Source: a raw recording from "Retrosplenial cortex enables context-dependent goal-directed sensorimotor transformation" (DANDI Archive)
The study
Thirsty head-fixed mice learn to lick for water after a brief (3 ms) deflection of one whisker, but only while one of two background noises plays; the noises alternate every 20 trials. Licking after a tone is always rewarded. The authors ask how context changes the flow of cortical activity from sensation to movement.

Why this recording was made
It is one of many task sessions and was not chosen for its content. Awake mouse RD043 (female, P85) is filmed by widefield fluorescence through the cleared skull over the left dorsal cortex; single cells are not resolved. GCaMP6f in layer 2/3 excitatory neurons (line inferred; the file says GFP) brightens with population calcium. One panel shows dF/F minus each pixel's 25th percentile, from -1.0% (black) to +2.9% (white). Blood volume, not corrected, and movement also alter brightness. Anterior is right, lateral up, midline at the bottom; the top right corner is outside the brain. Approximate positions (% from left, top): whisker S1 (36,42), whisker S2 (34,26), whisker M1/M2 (70,81), retrosplenial (43,90). The clip covers 29.85 s; each frame averages 15 raw frames (0.15 s), lightly smoothed. Pink noise plays (whisker not rewarded). Whisker deflection at 2.9 s; no-stimulus trials at 12.2 and 20.4 s; no lick response in any. Other movements are not listed.

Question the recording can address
Does cortical fluorescence change around the whisker deflection or at other times, and if so where and when?

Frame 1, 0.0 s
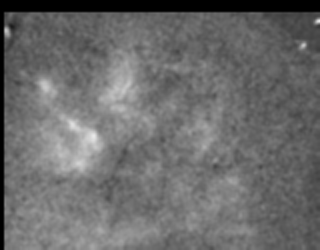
Layer 2/3 excitatory neurons across the left dorsal cortex are being read as a population: when they fire, calcium enters and GCaMP6f brightens, so each patch pools many cells and their processes. In mice, a whisker deflection reaches whisker S1 through the brainstem and thalamus. S1 and S2 excite each other and project to frontal whisker motor cortex, from which activity can be passed on toward licking. The experiment asks whether context gates that flow; here pink noise makes the coming deflection unrewarded, and the mouse will not lick to it.

Nearly three seconds before the deflection, the cortex is already active in patches. The strongest signal lies posterior and medial to whisker S1, probably in visual cortex, with a sharper anterolateral edge and a separate focus further posterolateral. Neurons at the lateral side of whisker S1, extending toward S2, are nearly as active (about 1.8%), perhaps from self-generated whisking, though no movement record confirms this. Whisker motor and retrosplenial regions are only faintly raised, and anterior cortex is low. This looks like ongoing, area-specific activity rather than a uniform brain-wide state, although blood volume could contribute; the thin dark line is probably a vessel. Any evoked response must be judged against this uneven baseline.

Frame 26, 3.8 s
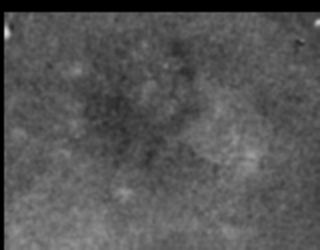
The whisker deflection drives a brief, localized response in sensory cortex. Earlier, at 1.9–2.4 s, layer 2/3 neurons anterolateral to whisker S1 and in frontal cortex lateral to whisker motor cortex fire together without a stimulus; the sensory focus reaches about 2.3%, nearly as strong as the evoked peak. That activity subsides, then a broad posterior and anterolateral rise appears in the frame spanning the deflection, so the response rides on ongoing activity. About 0.1–0.4 s after the deflection, neurons brighten most in compact foci at whisker S1 (2.5%), with a broader patch around S2 extending posteriorly and a weaker one posteromedial to S1. This fits the focal S1 and S2 responses known from other mice [PMC8285666]; S2 lags S1 by only about 3 ms [PMC6972923], so 0.15 s frames cannot order them. The part posterior to S2 fades last. Whisker motor cortex shows no comparable focus.

By 3.8 s the response is gone, and S1 and its surroundings are darker than before the stimulus. Inhibition or reduced firing could contribute, but so could a stimulus-driven rise in blood volume absorbing light. A modest anterior patch, mostly lateral to whisker motor cortex, is now raised; similar activity appeared before the deflection, so it cannot be assigned to the stimulus. The unrewarded context therefore does not abolish the sensory response, but one trial cannot show whether it weakens onward transmission.

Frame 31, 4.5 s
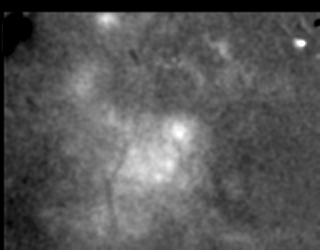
The mouse probably moves its body now, and layer 2/3 neurons in limb and trunk somatosensory cortex respond. Until 4.2 s, activity is sparse: the anterior patch fades, a small focus appears anterolateral to whisker S1, where neurons fired before the deflection, and sensory cortex behind it stays dark. At 4.3 s, vessel outlines and window-edge features shift abruptly, indicating that the brain moved. A broad patch anteromedial to whisker S1 brightens at the same time, then intensifies by 4.5 s with a compact focus at its anterolateral edge. A smaller patch posterior to S2 rises with it. The outlines change little during that rise, so displacement alone is a poor explanation.

By position, the patch probably covers hindlimb and trunk S1 and the focus forelimb S1, driven by touch and proprioceptive feedback, motor input, or both. Starting about 1.4 s after the deflection, this is unlikely to be a direct whisker response. Whisker motor cortex shows no matching rise. Posterior darkening coincides with the shift and cannot be read as reduced firing.

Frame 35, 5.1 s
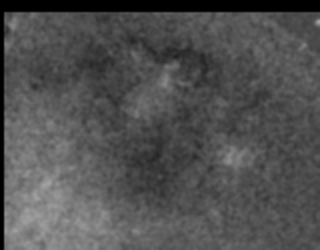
The movement-linked activation of limb and trunk somatosensory cortex ends. The putative forelimb focus and hindlimb–trunk patch weaken together from 4.7 s and are gone by 5.1 s. The patch posterior to S2 is strongest at 4.7 s, slightly after limb cortex, and fades with it. This decline fits neurons ceasing to fire, calcium being cleared and GCaMP6f releasing it. Vessel and window-edge outlines return toward their earlier positions over the same period, so the movement is probably ending, though realignment may add to the apparent fall.

By 5.1 s former limb–trunk cortex is darker than its surroundings. Delayed blood-volume absorption is plausible, as is reduced firing; the dark, branching band farther lateral suggests a vascular contribution.

A small frontal focus, lateral to whisker motor cortex, emerges at 5.0 s and strengthens, while weak activity lies just anterolateral to whisker S1. Posterior-medial cortex also brightens, partly as the displacement reverses. Over two seconds after the deflection, these look spontaneous or movement-related rather than evoked.

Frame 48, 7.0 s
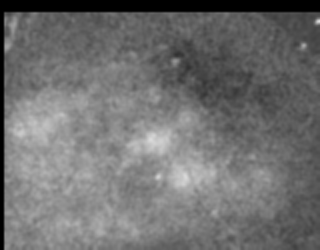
The cortex moves from quiet into a run of brief, shifting population activations, more than two seconds after the deflection and without a listed stimulus. Layer 2/3 neurons in posterior, probably visual, cortex brighten sharply at 5.7 s up to a clear anterolateral border, then fall by 6.0 s as activity becomes strongest in frontal cortex lateral to whisker motor cortex, over the expected tongue–jaw motor area. Foci anterolateral to whisker S1 follow at 6.5 s. By 7.0 s the lateral frontal patch has faded and two compact foci lie in putative limb sensorimotor cortex, over a broader posterior and medial rise. This patchwork suggests spontaneous, perhaps movement-related, recruitment of successive areas rather than one travelling wave. Slight changes in edge features allow for renewed movement, but would not by themselves create such foci.

The dark limb–trunk zone was deepest at 5.6 s, about 1.2 s after its activation began, and largely recovered by 6.5 s. That delay fits blood-volume absorption, though reduced firing remains possible.

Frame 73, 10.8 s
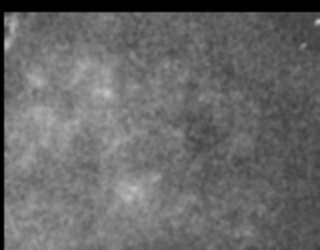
Layer 2/3 activity keeps shifting between areas without a stimulus, and it now recruits whisker cortex itself. By 7.7 s the limb foci have faded, while neurons from whisker S1 to a strong focus anterolateral to it brighten, along with a separate posteromedial focus. By 8.2 s the activity is concentrated in and medial to S1. Self-generated whisking could drive this, as could spontaneous recurrent activity, so whisker S1 activation alone does not identify a deflection response. Window-edge changes at 8.2–9.0 s allow for movement.

Lateral frontal and adjoining tongue–jaw cortex, active from 6.0 to 6.6 s, is darkest between 7.2 and 7.7 s and recovers by 9.0 s, again fitting delayed blood-volume absorption, though reduced firing remains possible.

An anterolateral focus and a putative hindlimb–trunk patch remain at 9.0 s. Neurons in posterior, probably visual, cortex then peak briefly at 9.2 s, above 2%, with a retrosplenial rise, before little is left at 9.6 s. A modest recovery spans posterior and putative forelimb cortex at 10.2 s; by 10.8 s the forelimb rise is gone, replaced by foci near S1–S2 and in medial parietal cortex. These separate, non-adjacent sites do not suggest one travelling wave.

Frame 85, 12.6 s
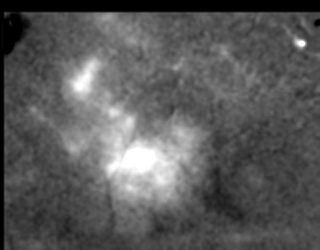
A body movement probably begins around the no-stimulus trial, and layer 2/3 neurons in limb and trunk somatosensory cortex respond more strongly than at 4.5 s. Beforehand, activity wanes: small foci near S2 and anterolateral to whisker S1 come and go, and one anterolateral to whisker motor cortex is visible at 11.7–12.0 s. By 12.3 s, putative hindlimb–trunk and forelimb S1 brighten together with a focus just medial to whisker S1, while window-edge features shift. By 12.6 s the hindlimb–trunk core exceeds the display range, and activity extends through whisker S1 to a separate patch posterior to S2, perhaps auditory cortex or the S2 border.

Touch and proprioceptive feedback, motor input and arousal could all drive this. Brain displacement sharpens some outlines but poorly explains the broad, growing activation. Cortex near whisker motor areas darkens, which displacement makes hard to interpret. Without a deflection, whisker S1 still activates, so trial timing alone cannot identify a sensory-evoked response.

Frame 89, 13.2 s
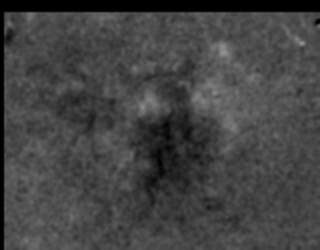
The movement-linked activation spreads briefly, then collapses. At 12.8 s layer 2/3 neurons are active more broadly across limb, trunk and whisker S1, although the hindlimb–trunk core is already shrinking. Nearly half of the limb–trunk signal is lost by 12.9 s and the rest by 13.2 s, which suggests that firing stopped abruptly while calcium was cleared and GCaMP6f released it; growing blood absorption may steepen the later part. Window-edge features return toward their earlier positions, so realignment may also contribute. Neurons medial to whisker S1, at the posterior edge of the trunk zone, stay active longest, until 13.1 s.

By 13.2 s putative limb and trunk cortex is darker than its surroundings, about 0.9 s after activation began, repeating the earlier sequence. Narrow, branching dark lines within it look like vessels and favour increased blood absorption, though reduced firing may contribute. Weak activity remains in frontal cortex lateral to whisker motor cortex, rising from 12.9–13.1 s, and in a small focus anterior to whisker S1; both could be spontaneous or movement-related.

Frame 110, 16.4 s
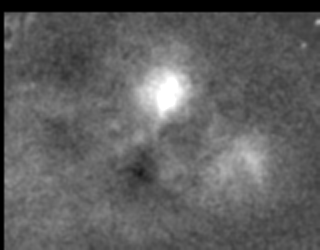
Blood absorption probably deepens the darkening over limb and trunk cortex, which passes the bottom of the display range from 13.4 s, is widest at about 13.7 s, some 1.3 s after activation began, and has largely lifted by 14.7 s. Reduced firing may add to it.

Layer 2/3 neurons in lateral frontal cortex become active from 14.0 s and peak at 14.1 s, beside the expected tongue–jaw motor cortex. By 14.7 s a stronger patch (2.7%) appears over the expected tongue–jaw S1. That order would fit a tongue, jaw or face movement followed by sensory feedback, but there is no movement record, and steady window edges show no sign that the brain shifted. Both sites are darker than their surroundings by 15.3 s, leaving a modest putative limb focus, and most cortex is quiet by 15.9 s.

By 16.4 s a compact population anterolateral to whisker S1 exceeds the display range, with a weaker frontal patch that reaches toward whisker motor cortex. The sensory focus lies about 1 mm posterior to the 14.7 s one, between the whisker and tongue–jaw maps, so it probably serves another part of the face. No listed stimulus explains this second sensory–frontal pairing.

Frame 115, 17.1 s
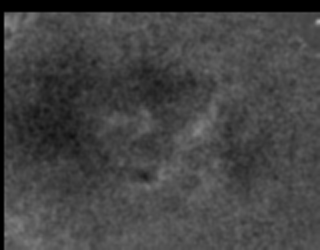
The paired sensory–frontal activation peaks and ends within about half a second. Layer 2/3 neurons anterolateral to whisker S1, probably in face S1 between the whisker and tongue–jaw maps, hold their strong activity to 16.7 s as the active core moves posteromedially. By 16.8 s only a weak remnant is left, displaced toward the anterior edge of whisker S1. Activity may have passed briefly to neighbouring cells, or the lateral side may simply have dimmed first. The frontal patch fades over the same period, so the two sites rise and fall together, consistent with shared drive, perhaps from movement, or with mutual excitation.

By 17.1 s the sensory site is clearly darker than its surroundings and the frontal site slightly so, a sequence that again fits delayed blood absorption, with reduced firing possible. Cortex posterior to whisker S1 and S2 darkens too, without a strong local activation in this interval, so quieter neurons, wider blood-volume change or movement are all plausible there. Only a faint band survives between the two former sites.

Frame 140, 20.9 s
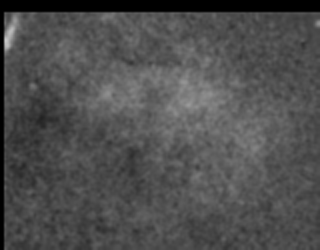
A large movement probably recruits whisker, limb and trunk cortex together. First, at 17.6–17.7 s, the sensory–frontal pairing returns as layer 2/3 neurons brighten anterolateral to whisker S1 and just lateral to whisker motor cortex. At 18.0 s a compact focus (2.1%) between whisker S1 and S2 leads, one frame before window-edge features shift strongly; by 18.2 s whisker S1 and putative hindlimb–trunk cortex join, and by 18.3 s they form a broad band with a separate anterolateral strip. Whisking that grows into body movement, with sensory feedback and arousal, could drive this order. Brain displacement may create part of the strip and the posterior and frontal darkening.

By 18.9 s the band has collapsed, and much of its former S1–limb extent is dark, consistent with blood absorption, reduced firing and incomplete realignment. Weak foci follow in anterolateral, posterior and putative limb cortex.

A diffuse anterolateral–frontal rise is already present at 20.3 s, before the no-stimulus trial; by 20.9 s it includes cortex around S1–S2. Without a deflection, no compact S1 response appears, and this rise is probably ongoing activity.

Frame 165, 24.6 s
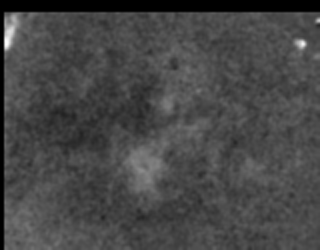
Without a listed stimulus, the strongly paired sensory–frontal activity returns. At 21.5–22.1 s, layer 2/3 neurons in posterior, probably visual, cortex and lateral frontal cortex are moderately active, while cortex just anterior to whisker S1 darkens. By 22.8 s that dark zone holds a compact focus exceeding the display range, probably face S1 next to the whisker map. Its weaker flank extends posteromedially into whisker S1, and a second patch lies just lateral to whisker motor cortex. Face movement with feedback could drive both, as could recurrent excitation.

By 23.4 s the core is lost and activity is weaker but widespread, with patches in posterior and parietal cortex and near retrosplenial cortex, perhaps reflecting arousal. At 24.0 s both former sites are dark, about 1.3 s after the focus appeared, again fitting delayed blood absorption, with reduced firing possible. By 24.6 s a putative hindlimb–trunk patch rises as features beyond the brain edge change, so body movement is plausible; whisker S1–S2 cortex stays dim.

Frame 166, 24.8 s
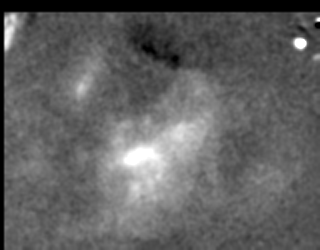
A body movement probably begins here, as layer 2/3 neurons in limb and trunk somatosensory cortex go from a weak rise to strong activation within about 0.15 s. The faint patch present at 24.6 s gains an elongated core in putative hindlimb–trunk S1 that exceeds the display range, with weaker activity extending medially and another focus in putative forelimb S1. From there, activity reaches laterally toward probable orofacial cortex. Touch, proprioceptive feedback and motor input could all drive this.

A separate patch posterior to S2 also brightens, repeating the 12.6 s pattern, so auditory or S2-border neurons may be recruited by movement, perhaps through self-made sound. Most of whisker S1 stays modest, with activity mainly at its medial margin, and frontal cortex lateral to whisker motor cortex rises only weakly.

Window-edge features shift, so the sharp lateral dark band, probably along a vessel, may reflect displacement or absorption rather than reduced firing.

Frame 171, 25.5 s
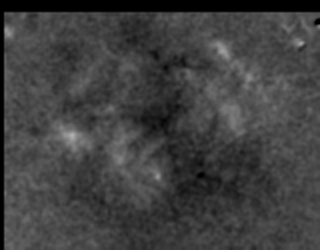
The movement-linked activation peaks at 24.9 s, then shuts down area by area. Layer 2/3 neurons in putative hindlimb–trunk S1 exceed the display range over a broader core, joined by a forelimb S1 focus and activity in whisker S1. The forelimb focus collapses by 25.1 s. Active cortex then forms a diagonal band from the patch posterior to S2, through whisker S1, to a core now centred more medially in the trunk zone, with a separate strip farther posterior. Trunk cortex outlasts the rest, until about 25.4 s, perhaps because postural feedback continues after limb input ends.

The lateral dark band largely lifts by 24.9 s as edge features shift back, favouring displacement as its cause. Edges keep realigning until 25.2 s and then change little, so the last part of the decline mainly reflects falling calcium, with growing blood absorption possible.

By 25.5 s cortex anterior and anteromedial to whisker S1 is dark, while weak foci appear near the probable visual border and in anterolateral cortex.

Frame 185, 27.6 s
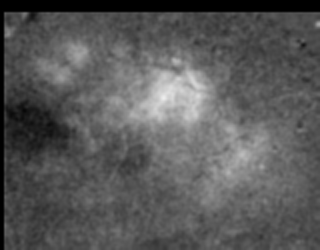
The paired sensory–frontal activity returns without a listed stimulus, first as a brief pulse and then as a slower, broader build-up. At 25.8–26.0 s limb, trunk and whisker cortex is dark with branching vessel-like lines, about 1.2 s after the movement-linked activation began, favouring blood absorption; a posterior, probably visual, focus persists to 25.8 s. By 26.3 s layer 2/3 neurons fire in compact foci in probable face S1 and, more strongly, near tongue–jaw motor cortex; both weaken by 26.6 s.

A weak tongue–jaw rise at 26.7–26.9 s lapses at 27.0 s, when neurons posterior and lateral to S2, perhaps auditory, are the most active. From 27.2 s the paired sites build up, until orofacial S1 forms a broad active patch at 27.6 s and the frontal activity lies nearer whisker motor cortex. Sustained face movement or recurrent excitation could drive this. Whisker S1 stays modest.

Visual cortex is darkest at 26.6 s, then brightens by about 1% within 0.15 s and partly dims again. Blood absorption may contribute to the slow darkening, but so sudden a rebound favours renewed firing.

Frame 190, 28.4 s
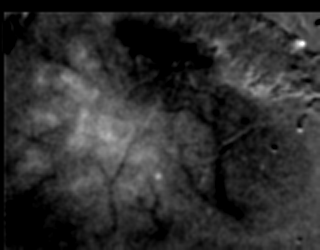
The sensory–frontal build-up peaks, spreads into whisker cortex, then gives way to what is probably the largest movement so far. Layer 2/3 neurons in orofacial S1 exceed the display range by 27.8 s, and by 27.9 s the core reaches the expected tongue–jaw S1. By 28.1 s activity extends posteriorly through whisker S1 toward S2, broken into compact foci, while a tight population just lateral to whisker motor cortex fires strongly. A face movement growing to include whisking would fit, as would recurrent spread between neighbouring areas.

By 28.2 s the anterolateral core and most frontal activity have collapsed, leaving a weaker band through and behind whisker S1. At 28.4 s patchy activity persists from there into posterior and parietal cortex, perhaps reflecting body movement and arousal.

Lateral, posteromedial and frontal cortex darken abruptly as vessels sharpen and features beyond the brain edge shift. Within 0.15 s, this is too fast and widespread for blood volume alone, so brain displacement probably dominates, and silencing cannot be inferred.

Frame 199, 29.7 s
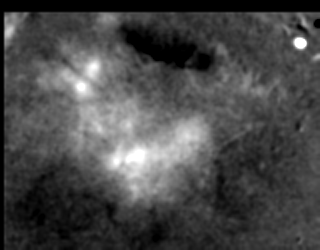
A second body movement probably begins after a short quiet period. The band through whisker S1 survives to 28.5 s but is lost by 28.8 s. Layer 2/3 neurons posterior to S2 then form a compact patch, divided by what is probably a vessel, that stays active to 29.6 s while most of the cortex is quiet until 29.3 s. These neurons can therefore be active without limb cortex. They lie at the front-to-back level of auditory cortex, known to span about 2–4 mm posterior to bregma [PMC4770424], so self-made sound could drive them, as could local recurrent activity.

At 29.4 s putative hindlimb–trunk S1 brightens as features beyond the brain edge change. By 29.7 s it exceeds the display range, joined by forelimb S1 and moderate whisker S1 activity, fitting touch, proprioceptive or motor drive. The posterior patch's foci now lie about 0.5 mm nearer S2, where a patch rose with each earlier limb–trunk activation, although the vessel barely moves. Different neurons are therefore probably active, perhaps at the S2 border. The lateral dark band fades by 29.4 s, then returns within 0.3 s, favouring displacement.

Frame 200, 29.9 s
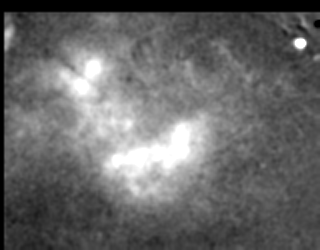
The limb–trunk activation is still building when the clip ends, as layer 2/3 neurons in putative hindlimb–trunk and forelimb S1 go from separate foci to one continuous active band within 0.15 s. Most of this band exceeds the display range, so its peak is unknown. Touch, proprioceptive feedback and motor input from a continuing body movement probably recruit neighbouring limb maps together. The two foci just posterior to S2 strengthen in place, favouring more firing in the same populations, and weaker activity through whisker S1 links them to the limb band. Whisker motor cortex shows no matching focus.

The lateral dark band vanishes in the same step, too fast for blood volume, so realignment probably explains it and some of the general brightening, but not the compact cores.

Across the clip, the deflection evokes a brief S1–S2 response, but many strong activations have no listed stimulus. Probable movement is therefore a major confound when interpreting single trials.

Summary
Layer 2/3 excitatory neurons process touch and movement signals in connected cortical areas, and GCaMP6f reports their pooled calcium. Activity was patchy and area-specific from 0.0 s. Within 0.1–0.4 s of the 2.9 s whisker deflection, neurons at whisker S1 and around S2 brightened briefly; by 3.8 s this was gone. Three activity patterns recurred without a listed stimulus:

Limb and trunk S1 activated at 4.3–4.7, 12.3–12.9, 24.8–25.2 and 29.4–29.9 s with shifting window edges, so body movement with touch and proprioceptive feedback is probable; at 18.0–18.3 s whisker S1–S2 led and limb cortex joined. Face S1, anterolateral to whisker S1, paired with lateral frontal cortex, notably at 2.0–2.3, 16.4, 22.8 and 26.3–28.1 s. Smaller patches moved between visual, parietal and whisker areas, as around 5.7–10.8 s.

Strong activations usually ended within a second, as firing fell, calcium was cleared and GCaMP6f released it. The same cortex often then darkened, probably through blood absorption, perhaps with reduced firing. The clip ended with limb–trunk activity still strong.

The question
Partly. Fluorescence did change around the deflection: a compact S1 response (about 2.5%) with a broader S2 patch appeared from 3.0 s, peaked at about 3.2 s and had ended by 3.8 s, without a comparable whisker motor focus. Its timing and place fit a sensory response in the unrewarded context, although a broad rise was already under way in the frame spanning the deflection. Cortex also changed at many other times, often more strongly, as at 12.6, 16.4, 22.8, 24.9 and 29.9 s, and a focus of 2.3% near whisker S1 came just before the deflection. Whisker S1 was active without a deflection at 8.2, 12.6 and 18.2 s, so one trial cannot prove the cause. The no-stimulus trial at 20.4 s lacked a compact S1 response. The clip cannot test context gating, because it contains one deflection, one context and no lick. In a GFP mouse of the same dataset, which cannot report calcium, cortex also brightened during the task, but diffusely and along vessels, so compact foci are safer evidence of firing than broad glow.

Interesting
1. Face S1 and lateral frontal cortex rose together repeatedly (2.0, 16.4, 17.6, 22.8, 26.3, 27.6 s). Their signals covaried beyond the field average (r about 0.65), with no lag at 0.15 s resolution. At 14.1–14.7 s a related pair over tongue–jaw cortex became active frontal site first. They may share a face motor loop, or excite each other; the pairing is clear, its cause uncertain. Face video, faster imaging and silencing one site would separate these.

2. Activated cortex often darkened locally about 0.7–1.4 s later; limb–trunk cortex did so consistently, being darkest 1.2–1.4 s after its activation began (5.6, 13.7 and 26.0 s). Increased blood volume is likely: some dark areas showed vessel-like branches, and limb–trunk cortex and branching vessels also darkened after task events in the GFP mouse. Blood absorption is known to change GFP signals about as much as activity sensors change [PMC12119086]. Reduced firing may still contribute; isosbestic imaging with electrical recording would tell.

3. A patch posterior to S2 rose with limb–trunk activity every time (4.5, 12.6, 24.8, 29.7 s), whereas a neighbouring patch about 0.5 mm farther posterolateral was active when most cortex was quiet (28.8–29.3 s). The first may be S2-border cortex sharing body input, the second auditory cortex hearing self-made sound. I am unsure; tone and touch mapping, sound recording and masking self-made sounds would test it.

